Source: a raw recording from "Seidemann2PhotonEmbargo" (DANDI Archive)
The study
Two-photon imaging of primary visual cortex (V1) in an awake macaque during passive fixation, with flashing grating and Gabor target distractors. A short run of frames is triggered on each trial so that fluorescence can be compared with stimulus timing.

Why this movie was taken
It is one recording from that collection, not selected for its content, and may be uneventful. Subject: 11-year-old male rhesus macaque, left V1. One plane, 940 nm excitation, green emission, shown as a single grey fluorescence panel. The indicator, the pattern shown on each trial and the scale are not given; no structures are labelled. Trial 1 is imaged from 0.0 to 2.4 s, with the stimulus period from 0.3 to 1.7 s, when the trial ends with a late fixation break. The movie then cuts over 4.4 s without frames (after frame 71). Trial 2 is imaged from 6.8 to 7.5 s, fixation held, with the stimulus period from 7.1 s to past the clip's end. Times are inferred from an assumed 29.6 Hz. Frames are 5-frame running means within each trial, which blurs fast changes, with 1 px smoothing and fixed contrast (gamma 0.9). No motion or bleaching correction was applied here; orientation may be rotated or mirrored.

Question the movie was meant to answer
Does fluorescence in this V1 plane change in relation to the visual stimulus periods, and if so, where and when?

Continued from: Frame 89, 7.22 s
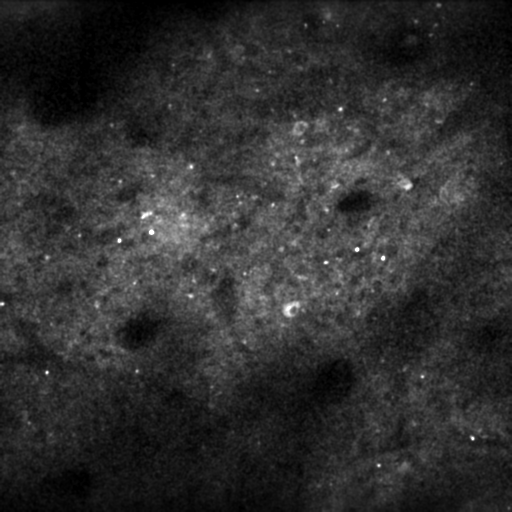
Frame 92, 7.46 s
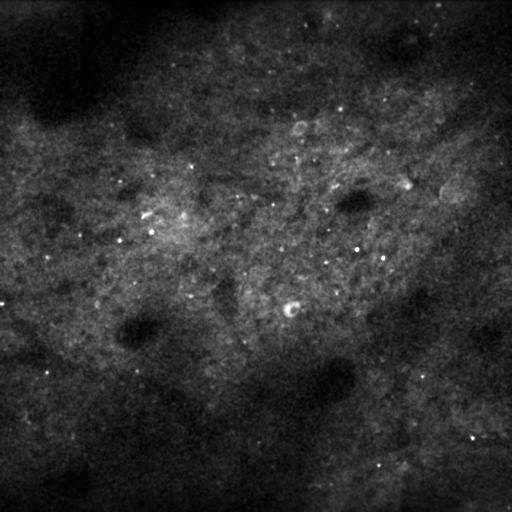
V1 does not repeat its trial 1 response by the end of the clip. About 0.35–0.4 s after trial 2's onset, neuropil to the right of and below the central oval is only about 3% above its new baseline, whereas at the same delay in trial 1 it was about a third brighter. The plane matches well and the same compact points and somata are present, so lost focus is unlikely to explain the difference. This trial may have shown a pattern or position these cells prefer less, or the trial 1 rises may not have been driven by the stimulus.

The glow around the left-hand cluster edges up slightly, and the dim margin above the patch has levelled off at nearly 30% over its baseline. A broad weak response is possible, but so is a change in background light.

Small shape changes continue, as the pale soma at the far right regains a curved rim. Imaging stops early in the stimulus, so a late response cannot be excluded, and many repeats of each pattern would be needed to show that the trial 1 rises are evoked.

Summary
V1 neurons driven by a grating or Gabor should fire and admit calcium, brightening somata and neuropil if the green indicator is, as is likely, a calcium sensor. Labels are stretched within trials, so real times are in brackets. In trial 1, neuropil to the right of and below the central oval brightened from about label 0.90 [0.37 s], peaked a third above baseline at 1.56–1.89 [0.64–0.77 s], and was back by about 2.54 [1.0 s]. It rose again from 3.36 [1.4 s] to about 20% at 4.02 [1.65 s] and fell after offset, by 4.92 [2.0 s]. A forked process, a tiny body beside a compact point and a body below the brightest soma rose and fell each time. Few places dimmed, so activity explains this better than a shifted plane. A different set in the left-hand cluster brightened after offset. Small movements altered cell outlines throughout, and a large displacement changed the plane by 5.74 [2.4 s]. Trial 2 began near the original depth at 5.82 [6.8 s] and did not repeat these rises by 7.46 [7.5 s].

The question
Partly answered. Fluorescence did change in trial 1: one region rose about 0.1 s after onset, fell while the stimulus period continued, rose again about 1.0 s later and decayed within about 0.3 s of offset. The timing fits a visual response, perhaps to separate flashes; V1 calcium signals follow each flash of a grating in awake macaques (PMC4956408), but no flash timing is given here. Trial 2, at the same depth and delay, rose only about 3% there, with a larger relative rise in the dim margins. Its pattern may have differed, or the trial 1 rises may be spontaneous: in mouse V1, stimulus-independent neuropil fluctuations are strong and coherent over at least 200 µm (PMC5519560). Two trials, with no blank and no stated pattern, cannot decide.

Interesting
1. The same region and processes brighten twice, about 1.0 s apart. Two flashes are fairly likely; spontaneous activity or pulse- or breathing-linked motion is less so, because the neuropil gains brightness with almost no place dimming. Align many trials to the flash times, include blanks, and record heartbeat and respiration.

2. A small body at the edge of the left-hand cluster nearly triples in brightness, starting about 0.1 s after offset, by label 5.17 [2.1 s], with a nearby horizontal process. It is dim again in trial 2 at a matching depth. Confidence in a calcium event is moderate; an off-response and activity linked to the fixation break remain open. Compare completed and broken trials with a calcium-insensitive red marker.

3. Several compact points keep much the same brightness while neuropil around them rises and falls. They may be lipofuscin, plausible in an 11-year-old macaque, or labelled boutons that were not active. Confidence that they do not follow the activity is good, but low on identity. Compare emission spectra, then check autofluorescence and synaptic markers in histology.

